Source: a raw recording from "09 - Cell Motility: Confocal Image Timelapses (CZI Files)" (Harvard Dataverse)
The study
Live cells with a constitutive red reporter were imaged in hydrogels (3D culture inferred) under three conditions, Control, Stiff and CondMed (inferred: untreated, gel stiffening, conditioned medium), with three gels each and three fields per gel, in four sessions. Species, cell type and gel composition are not stated.

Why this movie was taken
It is one of many recordings collected for tracking cell motility; this is Control gel 2, field 3. Left (grey): red reporter, maximum projection of 27 confocal planes, nominal step 5.67 µm. Right: the same signal in red over brightfield (middle plane only), used to track gel drift. Both panels show one 639 µm field, 1.07 µm/pixel. Nine frames, 1 h apart, labelled hours 37-45 (file clocks suggest about 2 h later; hour 0 is undefined). Drift is uncorrected, so shared motion is gel or stage drift; cells can brighten or fade by changing depth. Contrast is fixed within the movie and the brightest parts saturate. Brightfield also shows objects outside the imaged depth; large round outlines are unidentified.

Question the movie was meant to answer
Do cells in a control hydrogel move or change shape over these 8 h, once shared drift is discounted, and how?

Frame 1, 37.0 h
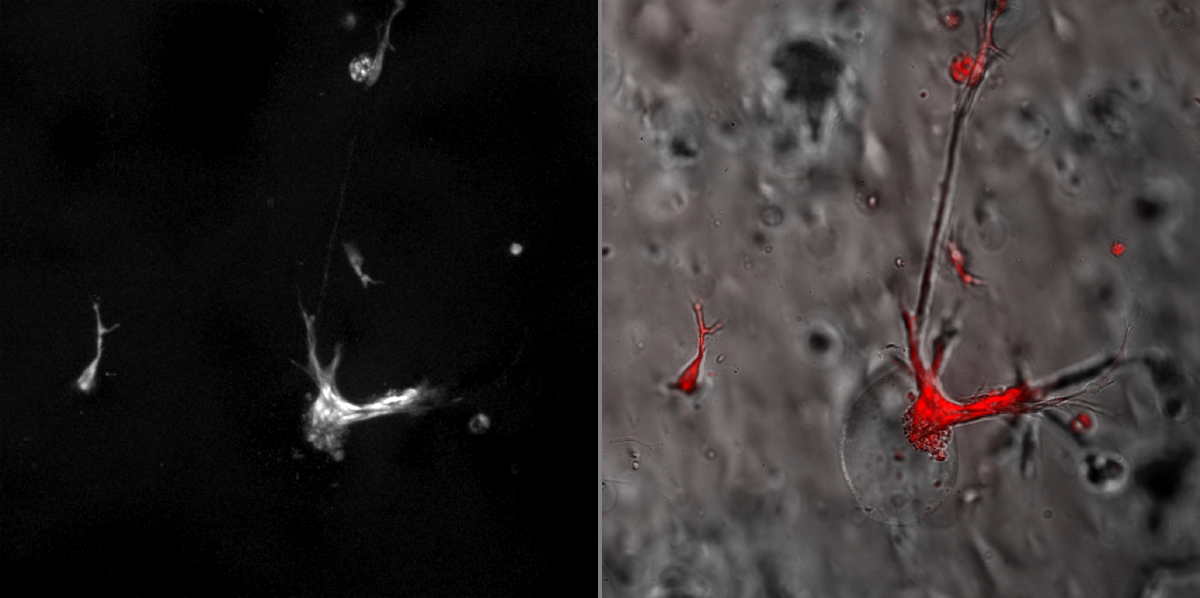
These are reporter-expressing cells that have spread inside a hydrogel, apparently in 3D. To move through such a matrix, a cell generally pushes out actin-driven protrusions, grips the gel through integrins if it offers ligands, and pulls its body forward by actomyosin contraction. Where the mesh is smaller than the cell, it must also degrade or push aside polymer. The experiment asks how far cells in the unstiffened control gel do this over 8 h.

At 37 h the population is already mixed. The dominant structure, possibly several cells packed together, sends a thick arm of parallel bright strands about 100 µm sideways and thinner arms upward from a lumpy, granular base. That base could be rounded cells, blebs or dying material; the reporter alone cannot say. A faint fluorescent thread runs roughly 250 µm toward an elongated cell above, along a straight double-edged path in brightfield. This may be a very long process, a retraction fibre or a channel opened by earlier migration.

To the left, a lone cell is polarized, with a compact body and a forked process nearly 100 µm long overall; a smaller branched cell lies above the cluster. Several round cells or fragments show no protrusions. Direction of travel cannot be judged yet.

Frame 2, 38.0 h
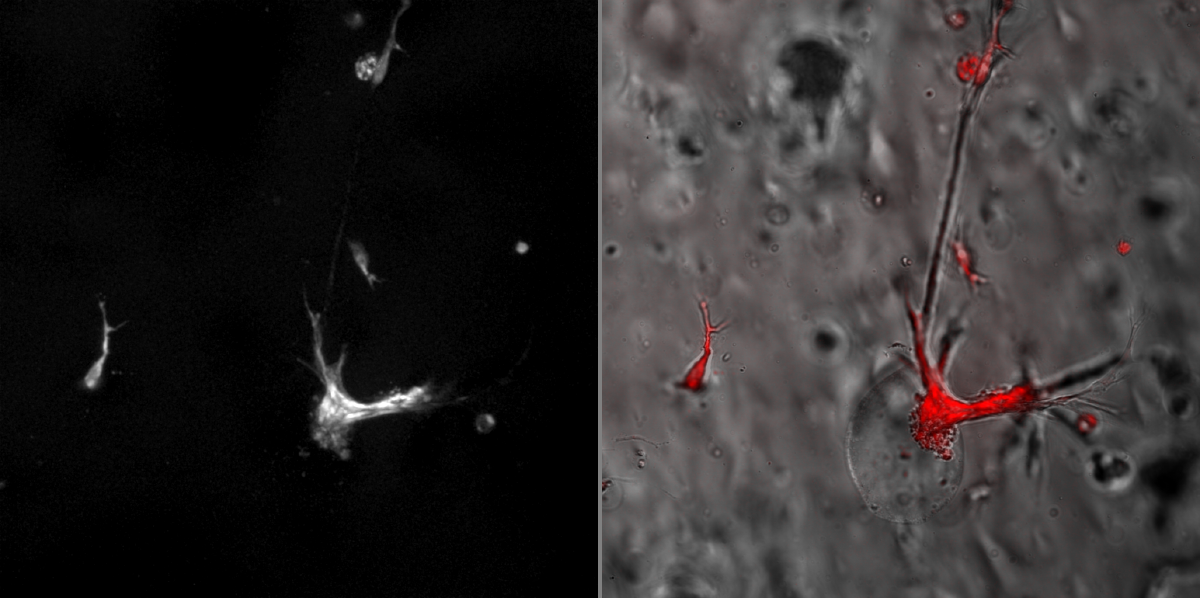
The cells hold their bodies in place this hour while some fine processes change length. The lone cell, the main cluster and the rounded cells all shift by about 6-7 µm together with the brightfield landmarks, so this is gel or stage drift and not migration. The lone cell keeps its compact body and forked process, and the cluster keeps its arms, spikes and granular base. Being elongated, then, does not mean a cell is advancing: these processes are probably held by steady adhesions, or confined by the gel.

The upper elongated cell is the clearest exception. A short side spike on its shaft, about 13 µm long at 37 h, now reaches about 20 µm and carries roughly twice the reporter, so cytoplasm is moving into it. It runs along a double-edged path that brightfield already showed, probably a groove in the gel or an older process being refilled. A fainter strand on the other side of the shaft is lost.

The small branched cell may be doing the opposite: the side prong of its fork is several micrometres shorter, while the fork's base stays put.

The faint thread persists, which favours a stable structure over a rapidly recoiling fibre.

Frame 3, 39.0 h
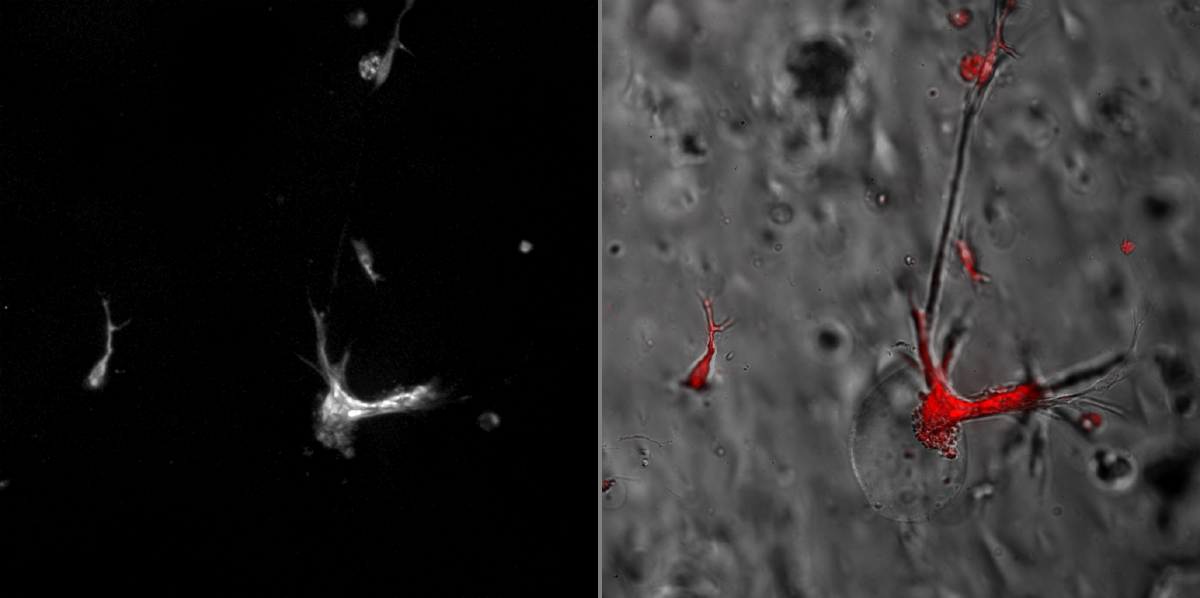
The cells again hold their bodies in place while their fine processes are remodelled in both directions. About 4 µm of shared shift carries both the cells and the brightfield landmarks, leaving no clear displacement of any cell body.

The upper elongated cell is the most active: its side spike now reaches about 25 µm, nearly twice its length at 37 h, although the labelled cells in general have dimmed slightly. This fits actin-driven extension along the double-edged path already present there. The cell's shaft has not bent or shifted toward the spike, so there is protrusion without a pull on the body.

The small branched cell is withdrawing a process instead. The side prong of its lower fork has gone from about 25 µm at 37 h to about 15 µm, while its body is as bright as before, so shortening is now more likely than fading.

The lone cell's distal process ends in a clearer pair of fine prongs, but its side branch is no longer than an hour ago. The cluster keeps its arms and granular base. The thread has dimmed along with the general background, so this is not evidence of retraction; its brightfield path is unchanged, suggesting a stable process or lasting track in the gel.

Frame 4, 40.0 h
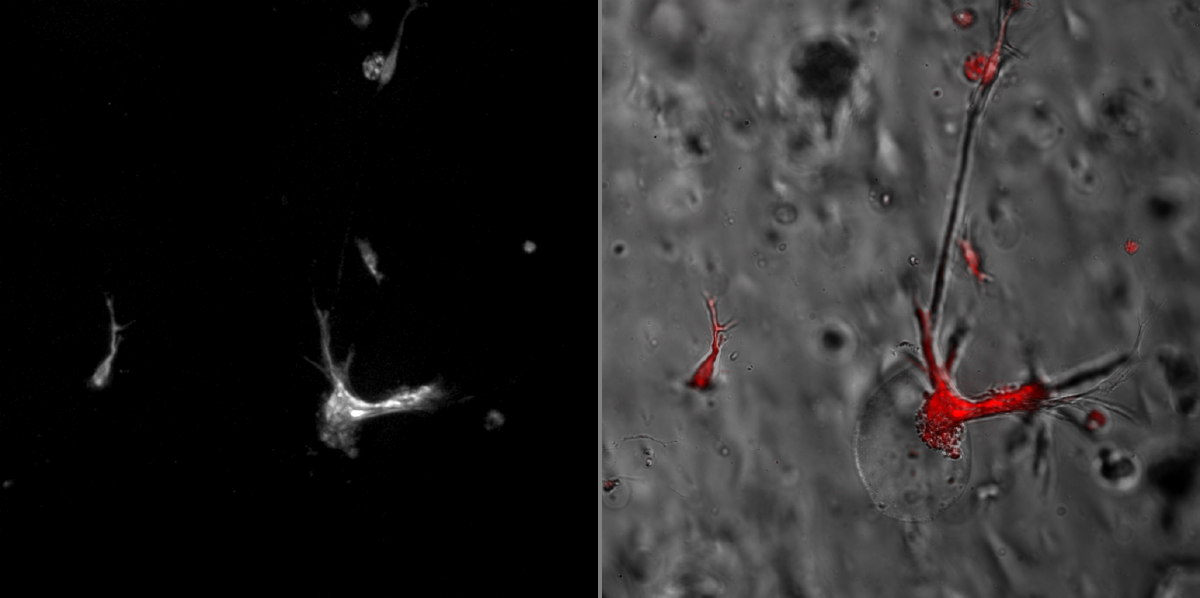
The upper elongated cell withdraws its side spike within this hour. The spike was about 25 µm long at 39 h, and now no reporter is continuous with the shaft there, although the cell body and the granular body touching it have dimmed little or not at all. The projection covers about 150 µm of depth, so a change of depth is an unlikely cause; retraction, or thinning below detection, fits better. The double-edged path in brightfield stays, so the cell has probably emptied a groove in the gel or left a very thin process in it.

The lone cell does the reverse. A spur about 17 µm long with a swollen tip now rises from its shaft below the existing side branch, where at most a slight corner stood an hour ago. It is probably a new actin-driven protrusion. The cell body, the branch point and the distal prongs keep their positions relative to nearby gel debris once about 4 µm of shared drift is removed, so the body has not been pulled forward.

The small branched cell keeps its lower fork, but the side prong is down to about 10 µm, which continues its shortening. The cluster and the long track are unchanged, consistent with anchored or confined cells.

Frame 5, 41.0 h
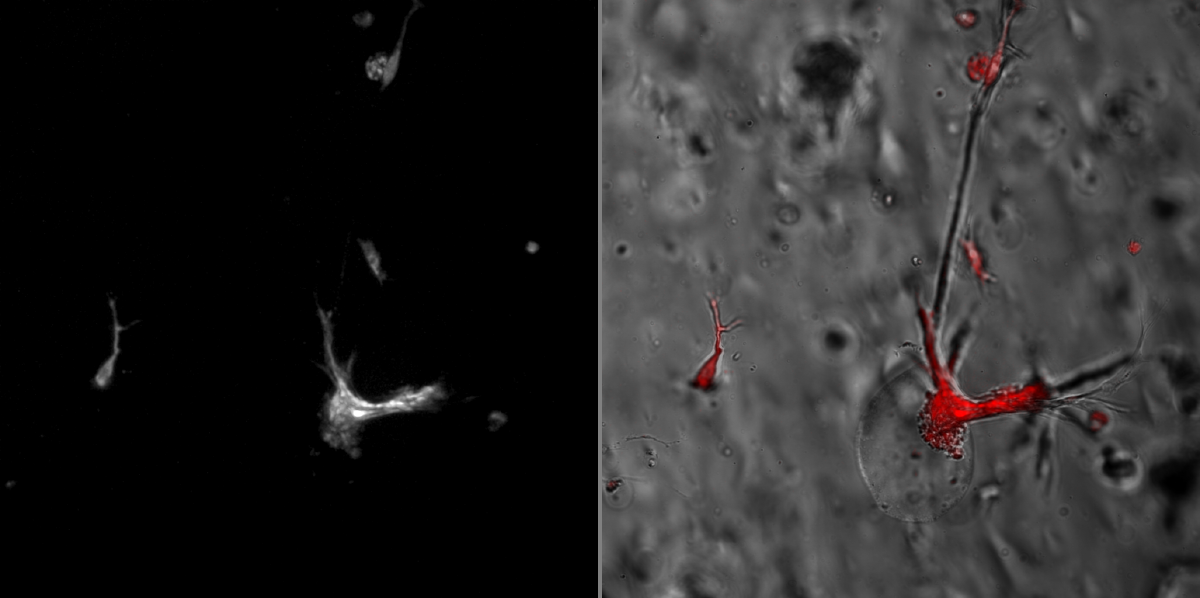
The lone cell's possible new branch has not lasted. The spur beside its shaft at 40 h is gone, and only a slight corner remains lower on the process. If it was a real protrusion, it was withdrawn within an hour, as happens to exploratory protrusions that fail to form stable adhesions in other cells. A process swinging toward the viewing axis would also look shorter, so a lasting third branch is not established. The older side branch and distal prongs persist, which suggests better-anchored processes, and any lengthening of the side branch is too small to count.

The cluster may be remodelling too: the outer 10 µm or so of its thin side spike has lost its reporter, while its main arms and granular base hold their form. The upper elongated cell has not sent its side spike out again. The small branched cell's side prong stays short.

About 3 µm of shared drift explains the displacement of the cell bodies relative to gel debris, and the long track is unchanged in brightfield. So the cells still show no net migration, only local probing and withdrawal around fixed cell bodies.

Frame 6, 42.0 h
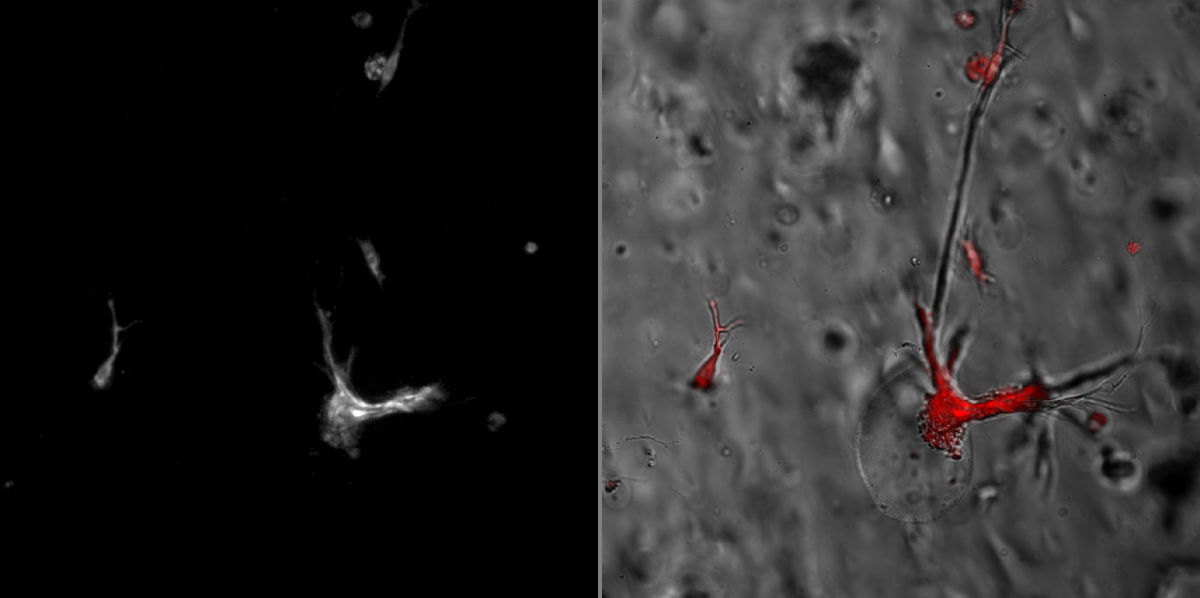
The lone cell sends out its spur again. A thin process about 12-15 µm long now rises from the same corner of the shaft that was bare an hour ago, even though fluorescence is slightly dimmer overall, so better detection cannot account for it. Regrowth from one site suggests that the cell keeps a local focus of actin assembly or adhesion there, or that the gel offers a path at that point. Its body and side branch stay put. Its distal prongs look fainter, which could be slight retraction or the general dimming.

The other cell bodies remain anchored or confined, and this hour tests that better because the shared drift is only about 1 µm. The cluster's bright junction, arms and granular base, the small branched cell and the rounded cells all keep their places relative to gel debris. The parallel strands in the thick arm persist without the arm advancing. They could be cytoskeleton-supported folds or aligned cells, but this reporter cannot show whether they are under tension.

Beyond the thick arm, brightfield shows slender processes with little detectable reporter. One forks farther out, and a swelling along it is clearer. Local remodelling would fit, but so would a focus change.

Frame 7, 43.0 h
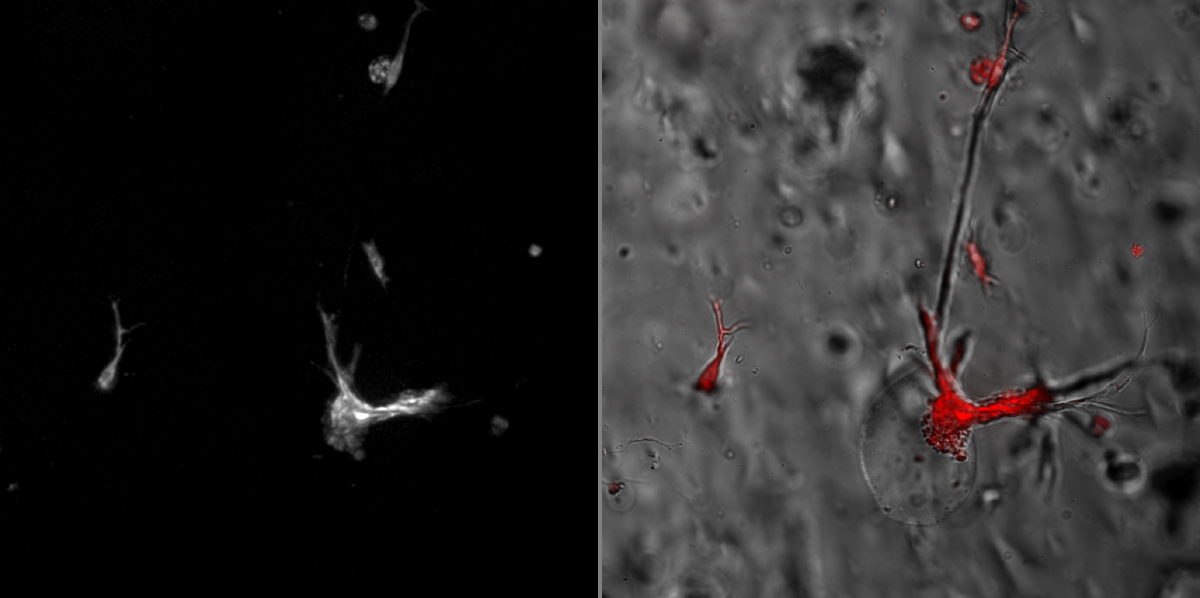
The cells still hold their bodies in place. About 5 µm of shared drift accounts for the displacement of the lone cell, small branched cell, rounded cells and cluster. The action remains at the fine processes. The lone cell's spur is still there and now reaches roughly 15-20 µm from the same site below its side branch. Having appeared at 40 h, gone at 41 h and returned at 42 h, it suggests a cell that probes repeatedly from one place, this time with a process that survives longer than an hour.

Some of the gain could be detection, because the long thread, the cluster's side spike and the labelled cells are all easier to see this hour. Faint reporter again shows beyond the thick arm, as it did at 37-39 h, identifying at least some of the fine brightfield processes there as belonging to labelled cells. One lower branch there reaches only about 5 µm farther in brightfield, too little to count as growth in a single focal plane. Nearer the cell, a small hook of reporter about 10 µm long has become clear on the underside of the thick arm's end, probably a new or refilled protrusion; the arm itself has not followed.

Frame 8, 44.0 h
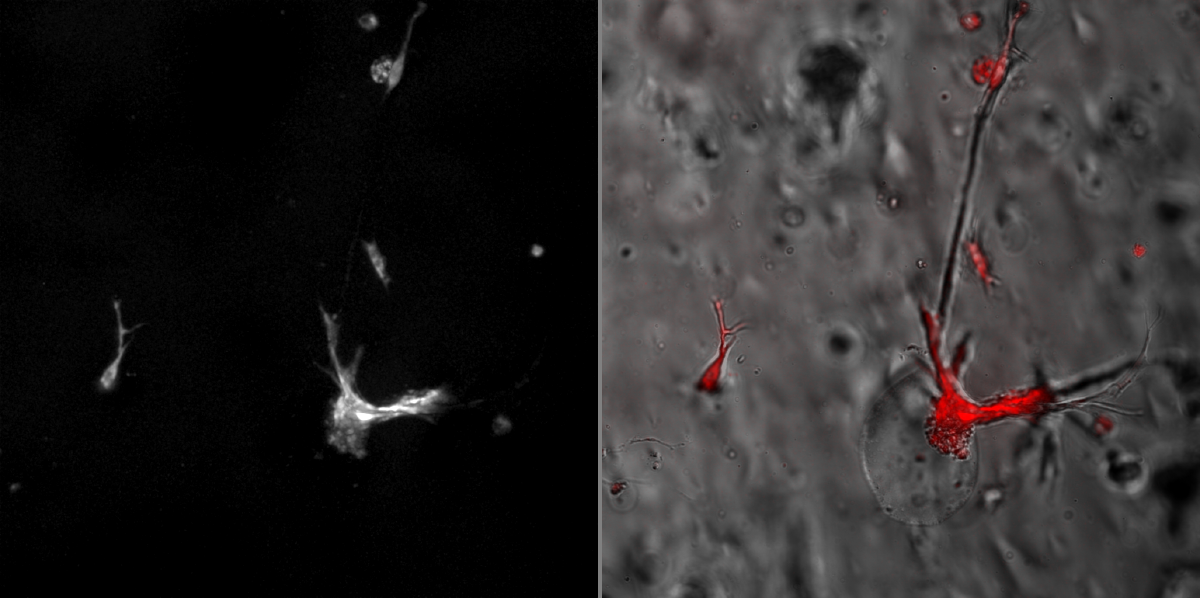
The cells still hold their bodies in place: about 2 µm of shared drift accounts for the shifts of the lone cell, the small branched cell and the cluster.

The lone cell's spur has lengthened to about 25 µm, though better detection of its faint tip may add to the gain. It has now been present for two hours at one site, which is more than a momentary bud, and probably has some adhesion or cytoskeletal support, though the cell body has not been pulled toward it.

The upper elongated cell's lower end also tapers farther, by several micrometres, along the track that leads toward the cluster. Part of this could again be detection.

The faint thread can be followed from near the tip of the cluster's upper arm to a little past the small branched cell. Its upper half, which at 37-38 h continued toward the upper elongated cell, is not recovered even though the cells are again as bright as then. That part has probably thinned, broken or lost its contents, while the brightfield track remains.

Reporter is also traceable farther beyond the thick arm. The lower branch there shows no advance in brightfield.

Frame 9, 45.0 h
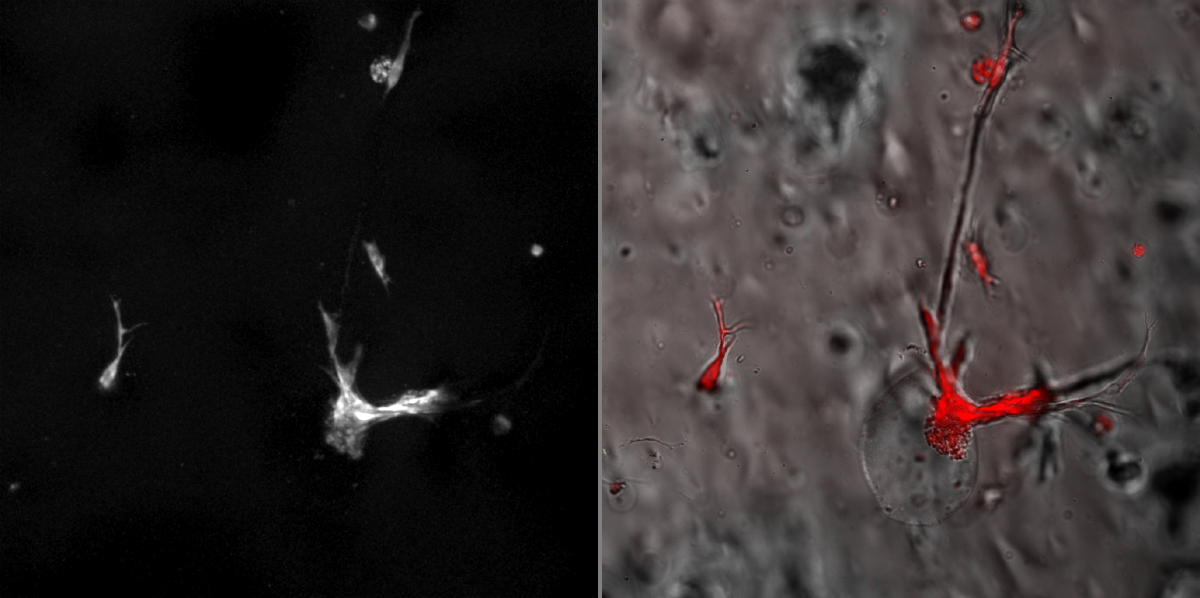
The upper elongated cell now pulls in its far end. At 44 h that process still reached the edge of the field with a broad tip; it now ends in a thin point about 10 µm short of it, although the cell body is at its brightest. Its opposite end keeps the taper along the track toward the cluster. Its body has not clearly moved, so this is a change at the tips, perhaps the start of a change in polarity.

The other cells finish anchored or confined, with drift now under 1 µm. The lone cell keeps its spur at about 25 µm. Reporter again traces a curved process more than 100 µm long beyond the thick arm, on the path it showed at 38 h, so this is an existing extension detected again. The cluster's side spike looks up to 10 µm shorter, but brightfield still shows fine processes there, so thinning could explain it.

Over 8 h, then, these control cells show no clear migration once drift is removed, but their fine processes extend and retract by 10-25 µm. Firm adhesion, a restrictive mesh or weak contractility could each keep the bodies still, and the movie cannot separate them. Hourly sampling will also miss briefer protrusions.

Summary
These reporter-expressing cells had already spread by 37 h and kept long processes while their bodies stayed in place. To travel through a gel, a cell generally has to protrude, grip, pull its body forward, and squeeze through or remodel the mesh. Only protrusion and withdrawal are visible here.

The bodies of the lone cell, small branched cell, cluster and rounded cells shifted with the brightfield landmarks by about 22 µm in all, mostly before 41 h, so this was drift. The lone cell put out a spur at 40 h, lost it at 41 h, and regrew it from the same site from 42 h to about 25 µm; its older side branch gained about 7 µm. The upper elongated cell extended a side spike to about 25 µm by 39 h and lost it within an hour; at 45 h its far end pulled in by about 10 µm. The small branched cell's side prong shortened from about 25 to 10 µm between 37 and 40 h. Adhesion, confinement or weak contractility could each explain the still bodies.

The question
In this field, the cells do not visibly migrate over 8 h. Comparing 37 h with 45 h, each main cell body stays within about 3 µm of its place relative to the gel. Cytoplasm shifts by up to about 6 µm along the small branched and upper elongated cells, mainly as processes change. For scale, one study of fibroblasts and tumour cells in degradable synthetic gels counted a cell as migrating only if it travelled more than a cell length in 6 h [PMC3857815]. Movement in depth would be missed.

The cells do change shape, by extending and retracting fine processes. The signal dips at 39-43 h and recovers, so faint tips in those hours are uncertain. But 37 h and 45 h have similar background, and between them the lone cell's spur is gained and the upper cell's spike and small cell's prong are largely lost. One field with few cells cannot represent all control gels or show how stiffening or conditioned medium compares.

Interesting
1. Cells may use and vacate lasting grooves. The upper cell's spike grew along a double-edged brightfield path and left it behind on withdrawal. A similar path, about 250 µm long, joins that cell to the cluster; its faint thread spans most of it at 37 h, but only the half nearer the cluster at 45 h. The thread could be a thinning process or a membrane remnant. I am confident that the paths persist, less so that they are empty. Membrane dye and fluorescent beads in the gel would help.

2. The cluster's granular base overlaps a large round outline, while its main arms extend beyond it; another control field (gel 3, field 1) also shows cells at round outlines. The cells may have grown out from a void, droplet or softer pocket that favours spreading. The overlap is clear, but the outline may lie at another depth. A brightfield z-stack with labelled gel and local stiffness mapping would test this.

3. Granular reporter-positive material sits beside spread cells twice: at the cluster's base and as a rounded body touching the upper elongated cell. A similar pair occurs in gel 3, field 1. It could be dying cells, blebbing cells or debris, and the pairing may be chance. Nuclear, viability and caspase stains, with counts of such contacts across fields, would separate these.

